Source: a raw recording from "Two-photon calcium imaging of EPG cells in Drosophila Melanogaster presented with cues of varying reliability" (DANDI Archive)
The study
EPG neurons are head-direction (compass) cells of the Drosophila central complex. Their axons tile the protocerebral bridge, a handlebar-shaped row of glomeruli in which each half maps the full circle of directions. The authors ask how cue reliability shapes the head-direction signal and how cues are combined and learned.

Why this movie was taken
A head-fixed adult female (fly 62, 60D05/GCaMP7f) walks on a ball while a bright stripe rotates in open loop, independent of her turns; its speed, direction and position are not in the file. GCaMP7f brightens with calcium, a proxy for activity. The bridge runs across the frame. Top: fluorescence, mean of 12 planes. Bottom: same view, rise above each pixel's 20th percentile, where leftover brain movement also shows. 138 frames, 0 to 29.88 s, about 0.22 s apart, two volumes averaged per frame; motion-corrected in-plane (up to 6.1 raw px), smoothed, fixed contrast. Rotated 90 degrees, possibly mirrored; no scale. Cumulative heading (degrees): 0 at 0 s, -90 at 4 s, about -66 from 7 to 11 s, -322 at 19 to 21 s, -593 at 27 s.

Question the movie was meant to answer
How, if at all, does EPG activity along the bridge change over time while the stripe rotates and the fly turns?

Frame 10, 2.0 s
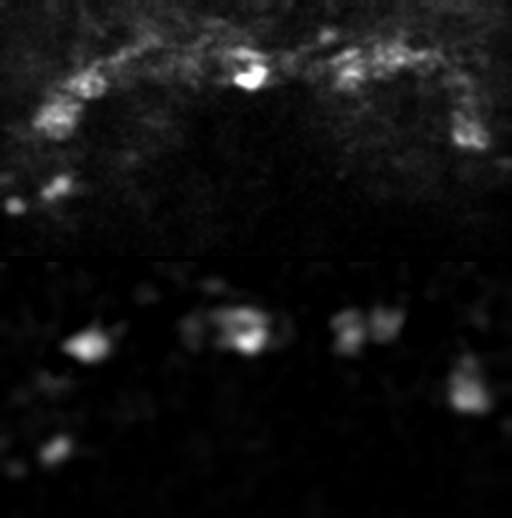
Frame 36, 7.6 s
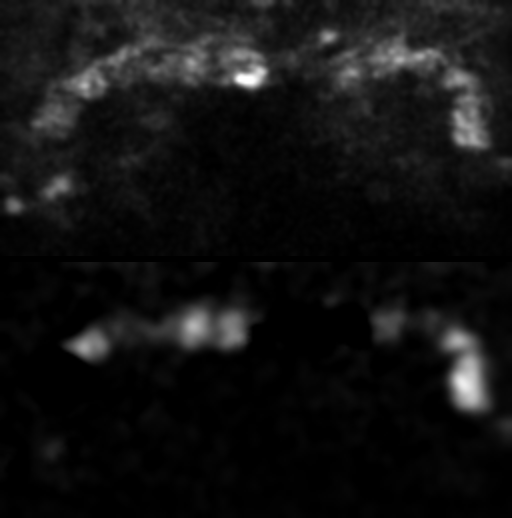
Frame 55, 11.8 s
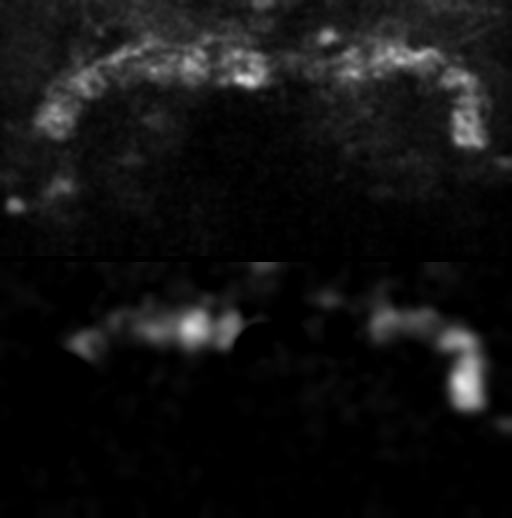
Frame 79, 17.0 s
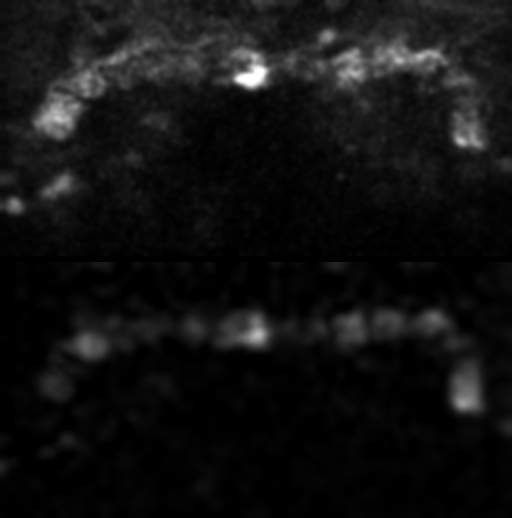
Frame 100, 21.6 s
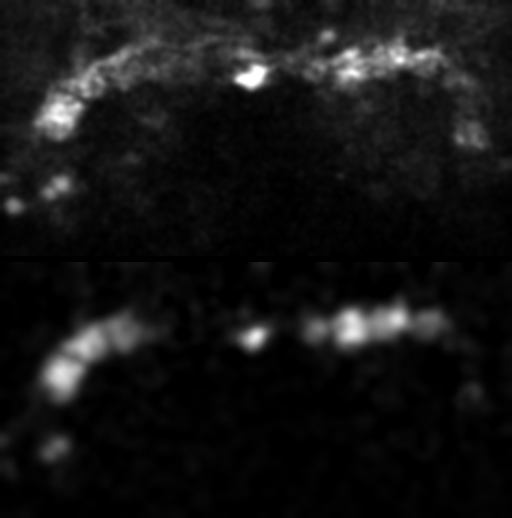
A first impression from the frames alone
The order of activity around the map appears to reverse between beats although the beat does not change. Seen: from 4.4 to 6.5 s and from 10.3 to 12.4 s the order is mostly seam, rival, far side, seam. At 0 to 1.3 s and 15.3 to 16.8 s it is rival, seam, far side, and at 19.6 to 21.2 s it crosses back from the far side through the seam to the rival group. Inference: a bump faithfully tracking a stripe rotating one way should always go round in one sense. Reversal with unchanged timing suggests that the stripe delivers a strong kick once per lap at one position, and that the bump then relaxes to either side depending on its state or on self-motion. The network would then be entrained in time without following the stripe's direction.

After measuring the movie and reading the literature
Fast stripe makes compass flicker; reversal not shown
While a bright stripe circled one fly about every two seconds, its compass activity mostly flickered between one fixed place and a second, slowly shifting place, which makes the order seem to change, but a true reversal of rotation could not be shown on any of about 15 beats.

Two tests could not be run: comparison with the stripe, whose position is not in the file, and repetition on unaveraged volumes. A direction relative to the stripe is therefore unknown.

The beat that the reader saw is real. Fifteen times in 30 s the seam group goes dark, about every 1.95 s and with constant phase. Left and right halves, separate cells, agree, and shifts, saturation or repeated frames do not account for it. The order of the other two groups does change slowly, but they often light together.

A change of order is not yet a change of rotation. None of 15 beats makes a full positive lap, and the apparent negative laps rest on hops of nearly half the map. Against a null with no direction, 5 to 7 of 44 windows rotate significantly in the negative sense and 0 of 44 in the positive. The method is able to see rotation: it finds it in 11 of 21 and 18 of 21 windows of two slower movies, always in one sense.

Several results go against my reading. Rotation is not absent, so pure flicker is rejected. Nine of 44 windows here are positive, against none of 21 in each slower movie. Positive loops at 13.9 and 19-20 s agree between halves and panels and pass weaker bounds. A whole-clip index has the other sign. A brief reversal is thus unproven rather than excluded.

What changes most clearly is where activity appears when the seam is dark: in 7 of the first 8 steps it moves the same way, from beside the seam through the far side to the rival side; the last six beats show no trend. That this causes the change of order is inference. So is the cause of the shift. In another fly, turning moved the bump the opposite way in map terms, so self-motion is a poor account of the shift, though it could explain the 13.9 s loop.

Processing matters. Each frame averages two volumes, about 40 degrees of a lap, and the calcium sensor is slow, so successive places may look simultaneous and true rotation may be underestimated. The 12-plane mean mixes depths, and the phase map is my approximation. The clip is one 30 s excerpt of one fly.

The source describes the condition; its figure could not be seen, and the text read does not mention this. The nearest paper opened is a model with limited following speed. Timing without steady following is supported in this clip; relaxation to either side is not established.

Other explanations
1. Self-motion pushes the bump the other way on some beats (about 15%). Sign now calibrated in one fly: in closed loop (fly 32) heading -3.99 turns gave bump +4.05 turns, so this fly's negative turns should push the bump positive if display orientation matches. For: it turns about -50 deg/s at the 13.9 s positive loop. Against: it is still at the 19-20 s loop; 270 deg of turning at 22-27 s gave no net winding until 27 s; the pole drifts negative, against that push. 2. Genuine beat-to-beat reversal set by network state under a one-way stripe (about 13%). For: rotation index +0.94 at 13.9 s and about -0.9 to -1 at 8 and 16 s. Against: 0 of 44 windows pass the family-wise bound. 3. Imaging or averaging (about 5%): see the report. Residual in-plane shift at most 0.4 px, no repeated frames, 0.1% saturated; axial motion not excluded. 4. Stripe changed direction (about 2%): Methods imply one speed per block, trace missing.

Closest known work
Nearest opened: PMC11365315 (selected passages), a ring attractor model whose bump cannot follow arbitrarily fast inputs and which averages or switches under conflict. Same: limited following. Different: simulation, no lap-locked alternation with a shifting second pole. PMC12321575 (passages opened): same data and condition, no direction analysis seen. Titles/abstract openings only: PMC11349202, PMC9286743, PMC5440168, PMC5306390, PMC5328262. PMC7753972 and PMC8115876 (visual remapping of the fly compass) were tried and are not in the open collection; unread. Left as new: only the description, in one clip, of this flicker and pole shift.

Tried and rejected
Data-driven circular embedding collapsed to two clusters; a linear anatomical phase map was used instead. Plain unwrapping failed at large hops (L and R differ by whole turns). Whole-clip rotation index at the beat frequency is +0.27, opposite in sign to the mean area of -0.28; this conflict is unresolved, and slow drift or the strong 20-27 s activity may cause it. My first bound (pooled 99.5%) was not family-wise; repeated with a family-wise bound and three null widths.

